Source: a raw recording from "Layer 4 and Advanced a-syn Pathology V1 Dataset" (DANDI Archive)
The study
Alpha-synuclein preformed fibrils, which seed Lewy-like aggregates, were injected into mouse primary visual cortex (V1), and neuronal calcium was later imaged there in live mice. Layer 4 was followed at 3-6 months and Thy1-jRGECO1a mice at 11-13 months after injection.

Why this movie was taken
It is one of many runs, not chosen for its content, collected to follow V1 activity at an advanced stage. The mouse is 13 months after injection; the file does not say whether it received fibrils or was a control. The run is labelled DG, read as drifting gratings; stimulus times are not stored. Two-photon imaging shows jRGECO1a, a red calcium indicator in excitatory neurons that brightens when they fire and does not label aggregates. Left: fluorescence, fixed contrast. Right: same field, dF/F against each pixel's 30th percentile in this clip, black 0% to white +61%; fine speckle is noise, embossed edges are motion. Raw frames 10-609 of 1500 (10 Hz) were averaged in fours: 150 frames, 0.4 s apart, 0-59.6 s. Frames were rigidly aligned and smoothed in time and space, blurring brief events; bleaching was not corrected. Scale not recorded; the view may be rotated or mirrored.

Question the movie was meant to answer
How does fluorescence in V1 neurons change over time during a visual stimulation run, and where in the field?

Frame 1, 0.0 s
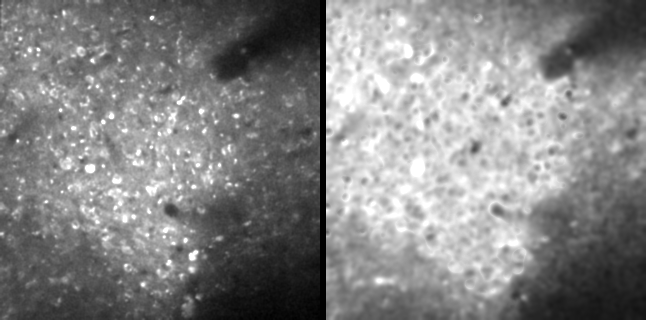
This is the visual cortex of a living mouse, where excitatory neurons expressing jRGECO1a sit in a dense neuropil of their own dendrites and axons. Spikes open voltage-gated calcium channels, calcium binds the sensor, and fluorescence rises within tens of milliseconds; in Thy1-jRGECO1a lines it then halves within about 0.1-0.2 s of the last response peak [PMC6181368]. In V1 generally, gratings drive neurons tuned to their orientation and direction, while running and arousal shift the whole network. The run asks how that activity looks 13 months after injection; whether this mouse carries seeded alpha-synuclein is unknown, and aggregates would be invisible here.

The tissue starts in a raised state: neuropil through the central and upper-left field lies well above its later baseline, and several somata, including one large cell left of centre, saturate the dF/F scale. Many small round spots rise less than the neuropil around them. Most of these sit on compact, bright fluorescence, fitting indicator that no longer responds, such as the lysosomal deposits known in these lines [PMC6181368]; a minority are dim and may be unlabelled cells or capillaries. The increase is thus carried largely by neurites. Blood vessels, which hold no indicator and absorb light, probably make the dark oblique band and shaded lower corner. A shared burst of input or arousal could produce this broad elevation, but uncorrected bleaching would also make the opening look bright, so only a later fall and recovery can separate them.

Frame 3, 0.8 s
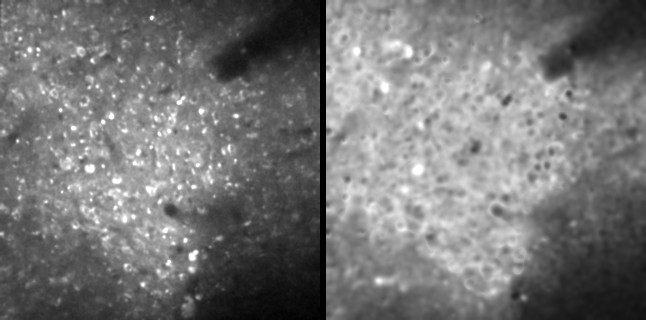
The shared calcium elevation is already draining away. Over 0.8 s the neuropil dims steadily across the central and upper-left field while staying above its later baseline, which fits population firing dropping off; the sensor itself releases calcium faster than this, although smoothing in time probably stretches the fall.

Individual neurons do not follow one time course. One soma in the upper-left neuropil fades almost into its surroundings, and a patch near the left edge does the same. The large cell left of centre shrinks from its saturated extent but stays bright, and a small soma near the upper-left corner holds or slightly gains while the neuropil around it falls. Those cells probably fired later or longer, or began with more calcium to clear. Uneven dimming does not exclude bleaching, because under one-photon light calcium-bound jRGECO1a bleaches within seconds while the calcium-free form hardly does [PMC4846379], so active compartments could fade fastest. A soma that gains against the fall is better evidence of firing. The round dark spots remain below the neuropil, consistent with bright structures that respond little to calcium.

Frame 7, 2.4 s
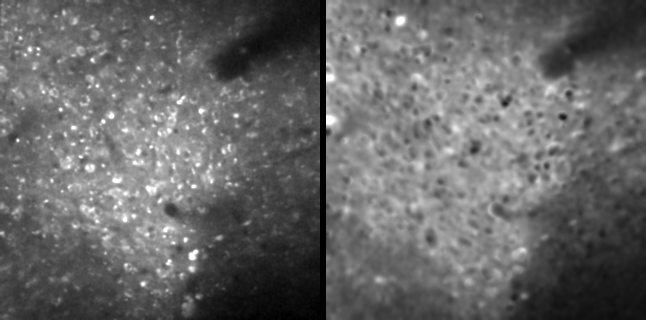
The active set of neurons is turning over while the shared calcium elevation drains in steps. Neuropil holds near its level until about 2.0 s, then dims broadly by 2.4 s. A plateau followed by a fall argues against smooth bleaching as the sole cause and suggests that network input lasted until near 2 s, then dropped.

The large soma left of centre regains saturated area at 1.2 s and stays bright to 1.6 s; by 2.4 s it has lost its saturation but still stands about 12% dF/F above the surrounding neuropil, so it probably fired again and had not yet gone quiet. The soma above it is lost by 2.0 s. Meanwhile a cell at the left edge lights up by 1.6 s, and another near the upper-left corner by 2.0 s, both staying bright as the neuropil falls. Different tuning to the grating could stagger them, but without stimulus times spontaneous firing is equally possible.

The dark spots stand out more from 1.6 s with embossed edges, so slight tissue movement probably contributes to that contrast.

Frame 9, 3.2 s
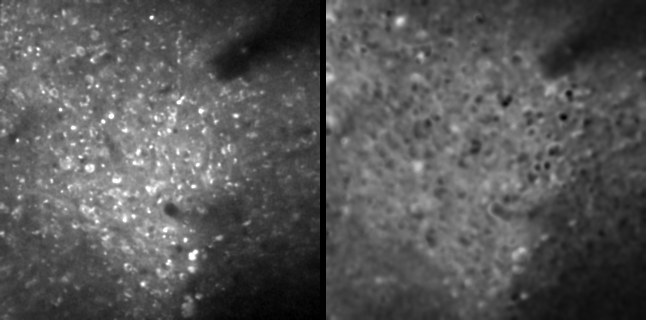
The shared calcium elevation keeps draining, with the neuropil dimming at both 2.8 and 3.2 s across the upper-left and central field and no new plateau. Network input has probably stayed low since about 2 s. The indicator unbinds within a few hundred milliseconds, so a decline lasting this long more likely follows fading firing or a slow bleaching component than sensor release.

The two late responders now follow. The left-edge cell has lost its saturated signal by 2.8 s, and the one near the upper-left corner shrinks, then dims by 3.2 s while staying above its surroundings. Loss of fluorescence within roughly a second fits a brief burst ending in each.

The large soma left of centre nearly holds its level from 2.4 to 3.2 s as the neuropil and a small neighbour fade, so it stands out more. Continued or renewed firing could sustain it, as could slower calcium clearance. The dark spots right of centre keep their contrast, but embossed rims there suggest movement contributes, so they are not evidence of suppressed firing.

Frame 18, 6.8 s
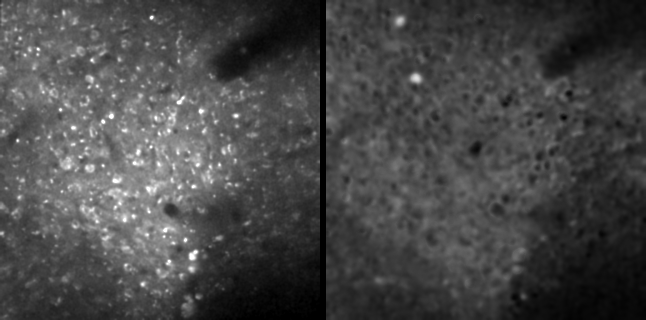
The network fires together a second time. Neuropil calcium keeps falling to 4.4 s, rises across the field by 4.8 s, is higher still at 5.6 s, then drops below its 3.2 s level by 6.8 s. Permanent bleaching cannot reverse, so this rise of about 9% in fluorescence fits shared synaptic input, although slow bleaching may continue underneath. Stronger embossing at 4.0-4.8 s points to tissue movement around the onset; the mouse may have moved or become aroused, or a grating may have begun. A focus shift could add to the brightening.

Individual neurons keep their own timing. The large soma left of centre fades by 4.4 s, then rejoins the shared rise, peaking at 6.0 s before dropping again by 6.8 s. A cell right of centre, beside the dark spots, is saturated at 5.6 s and gone by 6.4 s, fitting a brief burst. The cell near the upper-left corner, nearly lost at 4.4 s, recovers by 5.6 s. Another below it brightens at 5.6 s and saturates by 6.4 s. Both outlast the neuropil, probably through continued firing.

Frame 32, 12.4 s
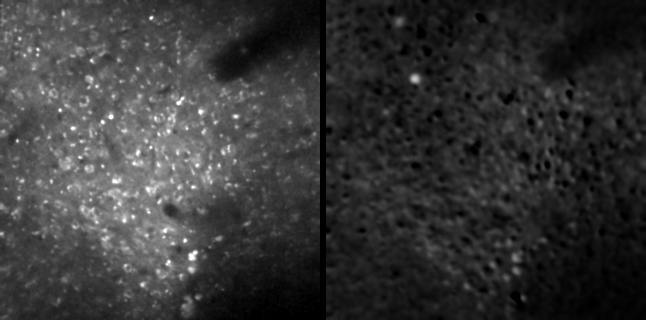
The shared input weakens in stages while one neuron keeps firing in repeated bouts. Neuropil calcium recovers slightly by 7.6 s, holds through 8.8 s, sags by 10.4 s, lifts a little at 11.6 s, then drops across the field by 12.4 s to its lowest level so far, probably as network drive falls and calcium is cleared. Strong embossing at 12.4 s means movement or a focus shift may deepen that drop.

The soma below the upper-left corner saturates at 8.8 s, nearly merges with the neuropil by 9.6-10.0 s, saturates again at 11.6 s and is fading at 12.4 s. This fits separate bursts, with calcium cleared between them, rather than one sustained discharge. The corner cell also dips at 9.6-10.4 s and partly returns, so the two may share input, although a focal shift could dim both. Two somata left of centre brighten together at about 11.2-11.6 s, fitting brief firing. Without stimulus times, grating responses cannot be separated from spontaneous bursts.

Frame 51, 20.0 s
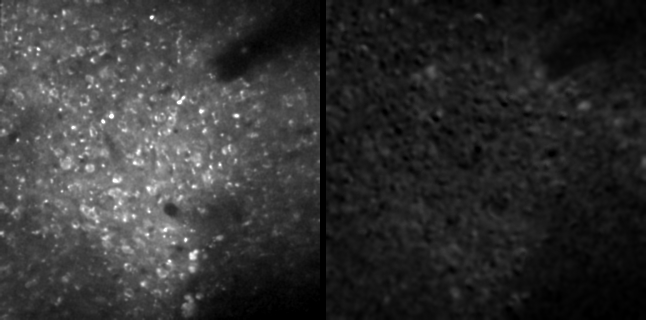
The network keeps firing together in short shared rises. Neuropil calcium climbs from 12.4 to 14.8 s, most clearly in the lower-left field, drops by 16.0 s, rises again to a higher peak at 17.2 s, falls sharply by 18.0 s and lifts a little at 19.6 s. The 17.2 s rise, about 8% in fluorescence, exceeds the one before it, so shared input is fluctuating rather than simply waning. Bright compact puncta barely change across such swings, which argues against light absorption by blood as their cause.

The two upper-left neurons separate: the lower soma fades through 14.8 s and is nearly gone by 16.0 s, while the corner cell stays bright from 15.2 to 16.8 s before fading at 17.6 s. Opposite courses argue against a common focus shift and favour independent firing. The large soma left of centre fires again with the 17.2 s rise, after a weaker response at 14.4 s, and the left-edge cell is also bright around 16.4-16.8 s. By 19.6-20.0 s weak activity appears in a few cells on the right, including one below the oblique vessel.

The dark spots right of centre lose most of their contrast by 18.8 s as embossing there subsides, so displacement probably explains much of it.

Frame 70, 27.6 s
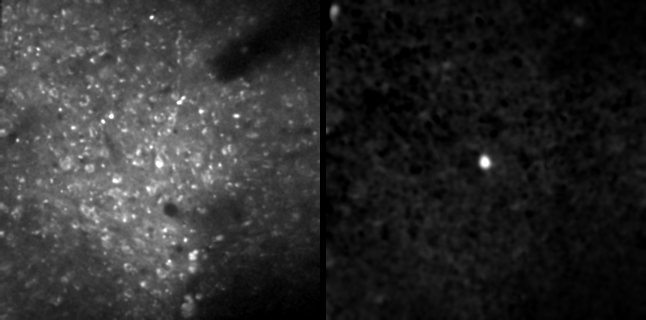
The network gives two small shared rises, then one large recruitment, and a few neurons outlast it. Neuropil calcium lifts at 21.2 s and again at 23.2 s, with lows at 22.4 and 24.4 s, rises about 11% across the field to a peak at 26.0-26.4 s and drops sharply by 27.6 s.

A soma in the upper-left neuropil lights up by 20.8 s and stays raised through both small rises to 23.6 s before fading at 24.0 s, fitting about three seconds of maintained or repeated firing rather than one short burst. In the large rise, several somata in the upper-left neuropil brighten together. A central neuron appears at 26.4 s, peaks near 27.2 s and remains saturated at 27.6 s as the neuropil empties, so it probably kept firing after the common drive ended. A cell at the upper-left corner follows a similar course, peaking at 26.8 s.

Scattered dark spots and softened puncta at 26.4-26.8 s suggest a focus shift, perhaps from movement linked to arousal, which could exaggerate the broad rise. It explains the two neurons' isolated, continuing signal less well.

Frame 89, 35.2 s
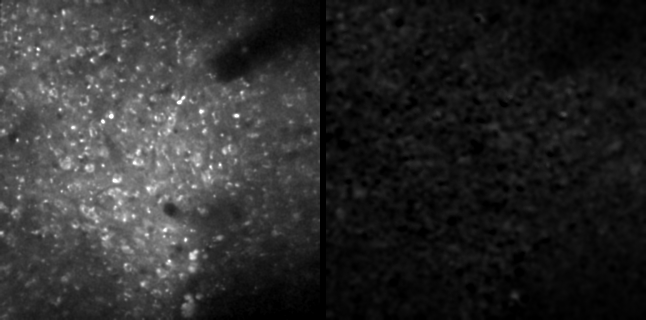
The network keeps swinging together around a lower level, and the central neuron's burst ends. That soma has lost most of its signal by 28.8 s and is indistinguishable from its surroundings by 30.0 s. Its fluorescence halves over about a second, slower than the sensor's own decay, so firing probably tapered off rather than stopped abruptly. The upper-left corner cell fades alongside it. Two other neurons answer later: one below the oblique vessel peaks at 31.6 s, and the cell right of centre that fired at 5.6 s fires again at 33.2 s and is gone by 34.0 s.

Neuropil fluorescence drops across the field at 29.6-30.0 s, recovers by 31.2 s, dips at 32.0 s, rises at 33.2 s, dips again at 34.4 s and is up by 35.2 s. These rises, about 5-10% in fluorescence, are as large as several earlier ones and look small only because values below baseline are clipped to black. Bright puncta do not rise and fall with the neuropil, so blood absorption is an unlikely cause and shared input a better one, but displaced specks at 30.0 s and embossing at 32.8 s mean movement may add.

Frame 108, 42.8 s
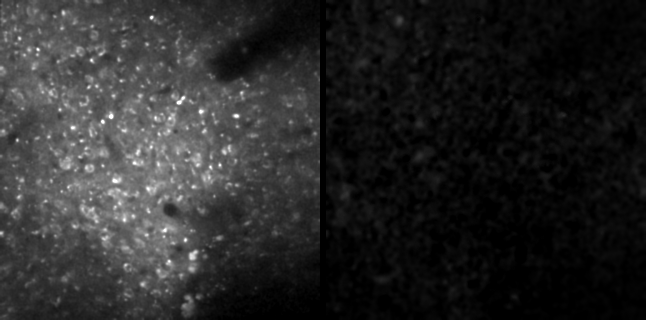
The network continues to rise and fall together, and sparse neurons respond within those swings. Neuropil fluorescence falls to or below baseline at 36.4 and 40.8 s, with returns at 37.2 s, about 9% in fluorescence, and at 41.6-42.0 s, about 5%. Clipping below baseline makes these look fainter than earlier rises of similar size. Shared input probably drives much of this, since bright puncta do not change in proportion, although embossing at 39.2 s confirms some movement.

Local changes are better evidence of firing. A soma in the upper-left neuropil brightens at 39.2 s and is lost by 40.4 s, fitting a brief burst. A cell below the oblique vessel brightens at 39.2 s, weakens after 40.0 s and returns at 41.6 s, when a second soma right of centre joins it; both are gone by 42.8 s. That second soma is the one that fired at 5.6 and 33.2 s, so the same neuron is recruited repeatedly. The pair may share input, though a common focus shift could shape the first cell's dip. The upper-left corner cell is faintly raised at 38.4 s and again at 41.6 and 42.8 s, so its activity may be resuming.

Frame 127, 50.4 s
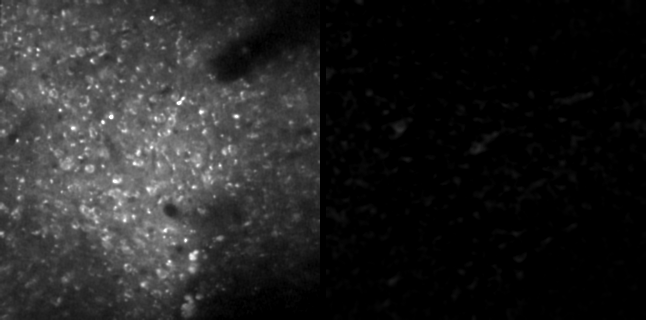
The network's fluorescence sinks toward its lowest level, interrupted by two shared rises in which a few neurons respond. Neuropil falls to or below baseline at 44.0 s, lifts across the field at 45.2 s, recedes at 46.4 s and is almost entirely clipped to black at 48.0-49.2 s. The underlying fluorescence then climbs about 8% to 50.0 s, a rise hidden because it starts below baseline. Lower input, uncorrected bleaching or focus drift could all hold the field down, so the black frames are not proof of silence.

Single cells are staggered within the first rise. A soma in the upper-left neuropil brightens at 45.2 s and is lost by 46.4 s, fitting a brief burst, while one right of centre persists weakly and a cell in the lower-left field appears at 46.4 s.

The same upper-left soma brightens again with the second rise, peaking at 50.0 s, which favours renewed firing in step with the network. A central patch beside a bright compact body has been gaining slowly on its surroundings since well before this and shows streaks sharing one slant, so gradual displacement or focus drift probably explains it better than a burst.

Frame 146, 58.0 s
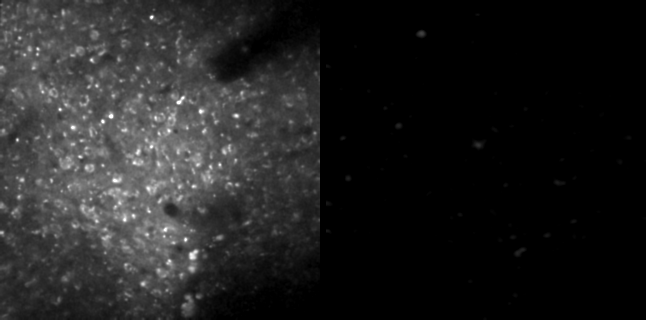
The network stays at its lowest fluorescence, but it is not silent. Neuropil is clipped to black almost throughout, yet the underlying fluorescence still climbs about 7% from 52.8 to 54.0 s before falling back to a low at 56.8 s, so some shared input probably continues. Movement is also evident at 53.6-54.0 s, and bleaching or slow focus drift could still hold the field under its baseline.

Single neurons respond against this background. A cell below the oblique vessel brightens at 51.2-51.6 s and is lost by 52.8 s, fitting a brief burst. The soma right of centre fires more strongly at 52.0-52.4 s and is nearly gone by 52.8 s; it is the neuron that responded at 5.6, 33.2 and 42.0 s, so it still answers late in the clip.

The central site stays raised throughout, with little change of its own as the field rises and falls, which fits slow displacement of a bright structure rather than firing; its neighbour brightens slightly at 55.2-55.6 s. A cell near the shaded lower corner rises from 56.4 s just as the tissue shifts, so movement may account for it. A ring-shaped soma in the upper-left neuropil appears at 57.6 s and is brighter at 58.0 s, probably starting to fire independently. Whether gratings drive any of these responses remains unknown.

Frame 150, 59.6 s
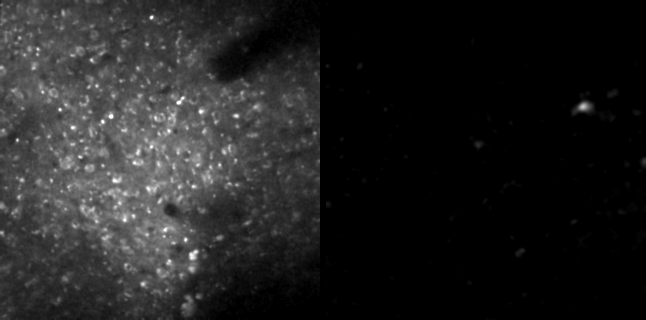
A few neurons on the right side of the field are recruited in sequence while the rest of the network stays at its low. Below the oblique vessel, one soma brightens weakly at 58.4 s. A neighbour joins it at 58.8 s, climbs steeply by 59.2 s and holds at 59.6 s as the first fades nearly away. A cell at the right edge also rises from 58.8 s.

The strong responder probably fired a burst, with calcium entering faster than it was cleared. It occupies the site that responded at 31.6 and 41.6 s, so this neuron or tight cluster is recruited repeatedly, now more strongly than before. A focus shift explains this poorly, because the central site and the cell near the shaded lower corner hold almost steady and the two neighbours run opposite courses. Shared input or similar tuning could recruit this cluster, but the lag does not show that one cell drives another.

The ring-shaped soma is gone by 58.8-59.2 s, so its response was brief. Neuropil remains clipped, although its underlying fluorescence has recovered slightly from the 56.8 s low, so these bursts show that individual neurons can still respond strongly late in the clip, without a visible broad recruitment.

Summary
Excitatory V1 neurons share synaptic input through a dense neuropil. Spikes admit calcium, jRGECO1a brightens, and clearance dims it again. The movie opens with neuropil raised across most of the field; much of that drains in steps by 4.4 s and the rest over the following tens of seconds. Riding on this decline are shared rises of about 3-11% in fluorescence, at 5.6, 14.8, 17.2, 26.0, 31.2, 33.2, 35.6, 37.2, 42.0, 45.2, 50.0 and 54.0 s among others. The later ones look faint in dF/F only because the field has sunk below the baseline and is clipped to black. Bright puncta do not change in proportion to them, so blood absorption or laser fluctuation is an unlikely cause; shared, fluctuating drive fits better, and neuropil modulations unrelated to the stimulus are known to be coherent across V1 [PMC5519560]. Movement or focus shifts accompany several.

Individual neurons keep their own timing. A soma below the upper-left corner responds in bouts at 6.4, 8.8 and 11.6 s, a central neuron outlasts the shared rise at 27.6 s, and a soma right of centre fires at 5.6, 33.2, 42.0 and 52.2 s.

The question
The movie answers partly. Fluorescence is highest at the start, about 1.5 times its late level, falls most steeply in the first seconds, and is lowest after 49 s, while shared rises continue throughout and do not become clearly rarer. Early dF/F change is broadest in the central and upper-left neuropil (0.0, 3.2 s). The shaded corner and vessel band look flatter, but dim pixels are damped in this measure and their faint light falls by a comparable fraction. Late change is clearest in isolated cells (52.0, 59.6 s). Where and when is therefore visible. Why is not: stimulus times are missing, so grating responses cannot be separated from spontaneous or arousal-linked firing. Uncorrected bleaching, movement and clipping leave the cause of the slow decline uncertain, and unknown treatment prevents any conclusion about alpha-synuclein.

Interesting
First, the elevation begins high near recording onset. A grating run of the same mouse sampled later in its course loses only about 5% in a minute, so the steep fall may belong to the start of scanning. It could be arousal, an early grating response or bleaching; calcium-bound jRGECO1a bleaches within seconds under one-photon light [PMC4846379], and the fall far outlasts the sensor's own decay. I am confident of the fall, not its cause. Comparing repeated scan starts, with and without gratings, while tracking pupil and running would separate these.

Second, many compact puncta stay bright in the fluorescence view from 0.0 to 59.6 s: their excess over the surroundings falls only about 13% while central neuropil falls by over a third, so they appear as dark spots in the early dF/F. They might be indicator trapped in lysosomes, known for Thy1-jRGECO1a mice [PMC6181368], or age-related lipofuscin. Confidence is moderate to high that they are nearly steady, low on identity. Spectral imaging, unlabelled littermates and lysosomal staining would test this.

Third, a site below the oblique vessel responds at 19.6, 31.6 and 41.6 s and most strongly at 59.2-59.6 s, and the soma right of centre recurs four times. Each may be one neuron recruited repeatedly by its preferred stimulus or by network state. Confidence in the recurrence is moderate to high, in the cause low; motion-corrected traces aligned to grating direction would test it.

